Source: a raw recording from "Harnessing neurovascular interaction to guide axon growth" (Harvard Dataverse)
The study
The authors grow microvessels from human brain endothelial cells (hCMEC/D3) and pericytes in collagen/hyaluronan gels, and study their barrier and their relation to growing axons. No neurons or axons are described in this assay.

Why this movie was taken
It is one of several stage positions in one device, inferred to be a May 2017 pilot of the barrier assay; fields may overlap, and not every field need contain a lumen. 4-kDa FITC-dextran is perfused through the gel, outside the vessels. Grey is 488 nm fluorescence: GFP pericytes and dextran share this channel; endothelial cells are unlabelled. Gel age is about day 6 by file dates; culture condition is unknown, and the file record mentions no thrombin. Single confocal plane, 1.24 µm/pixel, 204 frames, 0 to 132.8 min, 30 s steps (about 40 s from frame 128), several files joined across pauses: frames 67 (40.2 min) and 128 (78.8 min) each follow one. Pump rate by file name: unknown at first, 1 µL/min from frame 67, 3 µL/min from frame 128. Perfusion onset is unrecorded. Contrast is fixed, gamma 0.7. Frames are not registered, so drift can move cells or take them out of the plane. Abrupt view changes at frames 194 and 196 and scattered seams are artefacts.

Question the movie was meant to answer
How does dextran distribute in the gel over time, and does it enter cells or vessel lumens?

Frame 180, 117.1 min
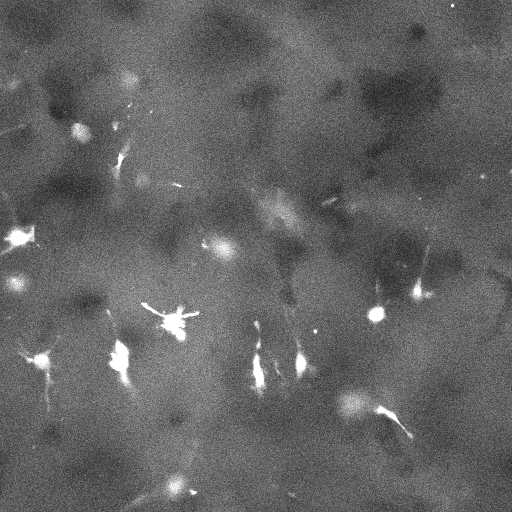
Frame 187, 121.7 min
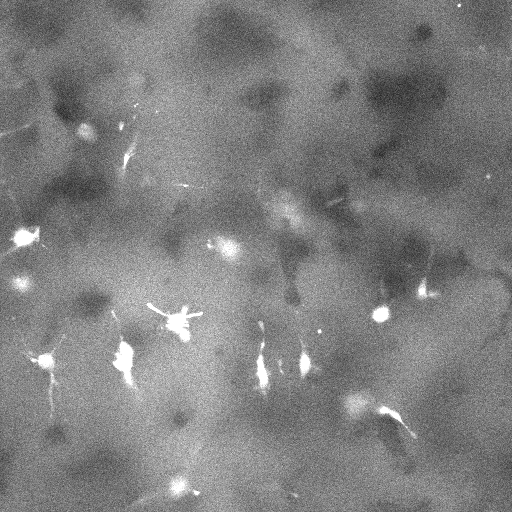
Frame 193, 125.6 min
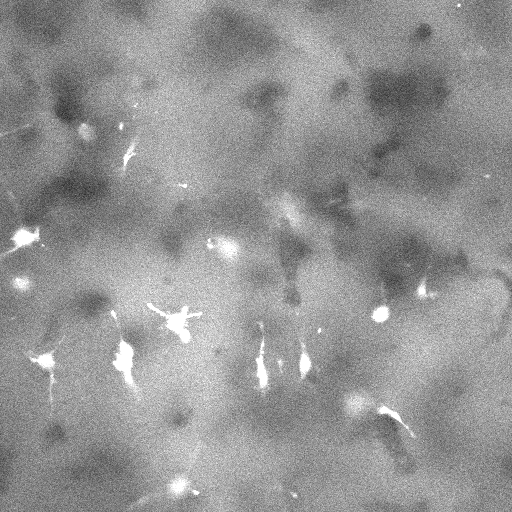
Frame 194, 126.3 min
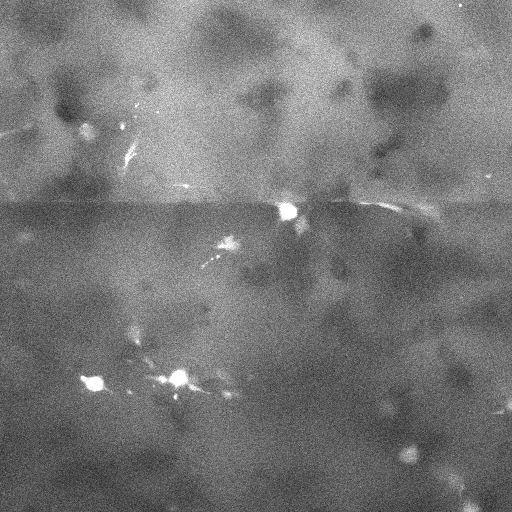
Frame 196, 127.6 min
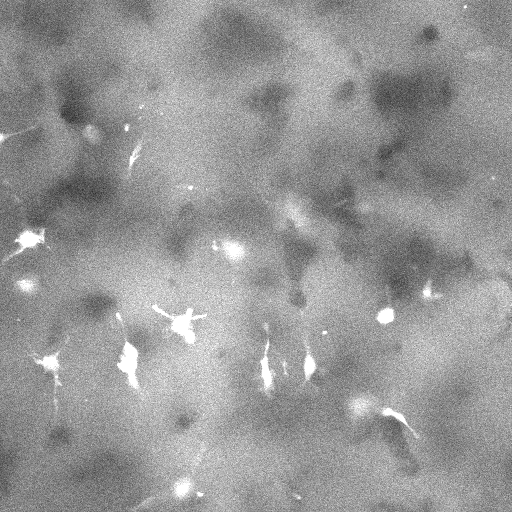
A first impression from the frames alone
Abrupt, delayed surge of dextran into the gel long after the pump change. Seen: after more than an hour of slow loading that did not respond to either pump change, the matrix brightens more than tenfold faster. The rise starts on the crowded side, crosses the field in about three minutes and then stops. The notes also record a simultaneous surge at a second position and a later, slower rise at a third. Known: 4-kDa dextran would diffuse more slowly than this over such a distance. Inference: a flow path opened in the gel or device, such as a cleared bubble or blockage, a crack, gel lifting from the wall, or pressure passing a yield threshold. Gel loading may then depend on discrete breakthrough rather than on the set pump rate. If so, permeability values from this assay could mix two transport regimes.

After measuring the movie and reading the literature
Dye flow abruptly began across a gel
In one device, after nearly two hours in which dye crept into the gel at a pace diffusion can explain, it swept across at a few µm per second and nearly doubled in brightness within minutes; what started this was not recorded, and it looks like a device event rather than biology.

The cause of this event cannot be tested: there is no pressure or flow log, no z-stack and no second device run the same way. What follows is one event in one device, seen in 4 of 4 fields opened.

The matrix does fill abruptly. In the main movie, dye loads at about 0.5 units per minute, with no acceleration at either pump change; this becomes 7.4 per minute and then stops. The rise starts at 117.3-117.9 min in three fields and at 119.9 or later in field 09. A much weaker acceleration begins a few minutes earlier in the three, so 'abrupt' needs that qualification. The front is a clean plane moving from the pericyte-rich left edge to the right, crossing the field in about 2.5 min. Ordered left-to-right fronts appear in 3 of 3 fields where they could be mapped.

A missing test was added. The same transport model was fitted to each phase, with a reversed-direction control. The main movie's slow phases need almost no flow, 0-0.3 µm/s, with an ordinary diffusion coefficient. The surge cannot be fitted without flow, in 3 of 3 fields. The speed is a few µm/s: 3 to 5 in the main field depending on treatment, and poorly fixed in fields 09 and 14. Field 09 loaded slowly from the right but surged from the left.

The instrument did not do this. Noise per brightness is constant, pericyte contrast does not rise, and field 09 lags by minutes. The fast rise lies within single files, so it is not a splice. A single plane, however, cannot tell flow through the gel from flow in a layer above or below it.

Why it began is inference. Onset falls about a minute after the recording restarted, in a run of short files, and all four fields shift in the flow direction by 2-7 pixels, then partly return. An unlogged pump, tubing or operator event is my first choice, at under even odds; the early acceleration speaks for gradual release of a blockage. A dark object in field 01 disappears only after onset. Gel lifting or yield is possible.

The first reader's flow path is therefore supported as flow, not as a crack or threshold. The wider claim about permeability values was not tested: the paper uses a 30-min perfusion at 2 µL/min, and neither of two short pilots surged. The passages of the paper that were read do not mention the event. Pump rate and gel flow disagreeing is known (nearest opened paper PMC7617951). New is only this filmed instance.

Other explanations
1. Release of a bubble, blockage or stored pressure, about 30%. For: no response to 3 µL/min for 38 min; precursor acceleration; a dark corner object in field 01 grows from about 80 min and is gone by 120.5. Against: seen in 1 of 4 fields, of unknown identity, and gone 2-3 min AFTER onset, so not shown to be the trigger.
2. Gel crack, lifting or yield, about 20%, including a flow layer out of plane. For: displacement differs between fields, and within field 14 by about 2 px left to right. Against: clear within-field gradient in 1 of 4 fields only; partial spring-back; planar fronts; no bright fissure in the sheets.
3. Laser, gain or focus change, <2%: constant noise ratio, no GFP contrast rise, field 09 lagging 2-5 min. Focus does drift, but that does not make a moving front.
4. Diffusion from a newly filled left boundary: fails in 3 of 3 fields up to D 500 µm2/s.
5. Cells opening or remodelling the gel, <3%: not tested directly; spread over fields within minutes.

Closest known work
Nearest: PMC7617951 (opened, passages). Same: transport across collagen in a chip set by advection and diffusion; says that with syringe pumps chip pressure depends very sensitively on downstream resistance. Differs: controlled, steady flow.
PMC10539030 (opened, passages). Same: dextran used to measure flow in collagen, 1 to >20 µm/s; constant-rate syringe pumping with outlet pressure climbing over time. Differs: no sudden onset.
PMC6632054 (opened, passages): trapped bubbles reduce perfusion or build pressure until device failure; no gel front.
PMC7231304 (opened, passages): bubbles as hydraulic capacitors with syringe pumps; no gel.
PMC7281095 (abstract only): air compliance gives a long delay.
Left as new: only this instance, a filmed switch from diffusion-like to flow-driven loading in one cell-laden gel.

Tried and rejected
Gain or laser step, and diffusion alone for the surge: rejected. Bubble as trigger: timing does not support it. Rigid stage jump as the whole cause of the shift: does not fit 2-7 px differences, but a common part is possible.
Against my reading or weak: GFP contrast fell rather than stayed level (0.72 in field 04, 0.53 in field 09; focus drift and unsaturated-pixel selection bias it down). The field 09 surge noise slope scatters and its fits give D from 0 to 500, with frames 196-198, 200 and 201 dropped around its late front, so its late arrival times are interpolated. Field 14's surge fit is poor (rms 0.08) and uses a 15th percentile because of saturation. Fits assume one dimension and a known left boundary. My first statement of 4.9 µm/s as the speed was too exact; absolute levels give 3. A check failed and was redone in a check.
Display or excerpt effects: fixed contrast and gamma were undone, and the fast rise lies within single files, so joining files did not create it. Clipping limits fields 01 and 14. One plane could hide out-of-plane flow.

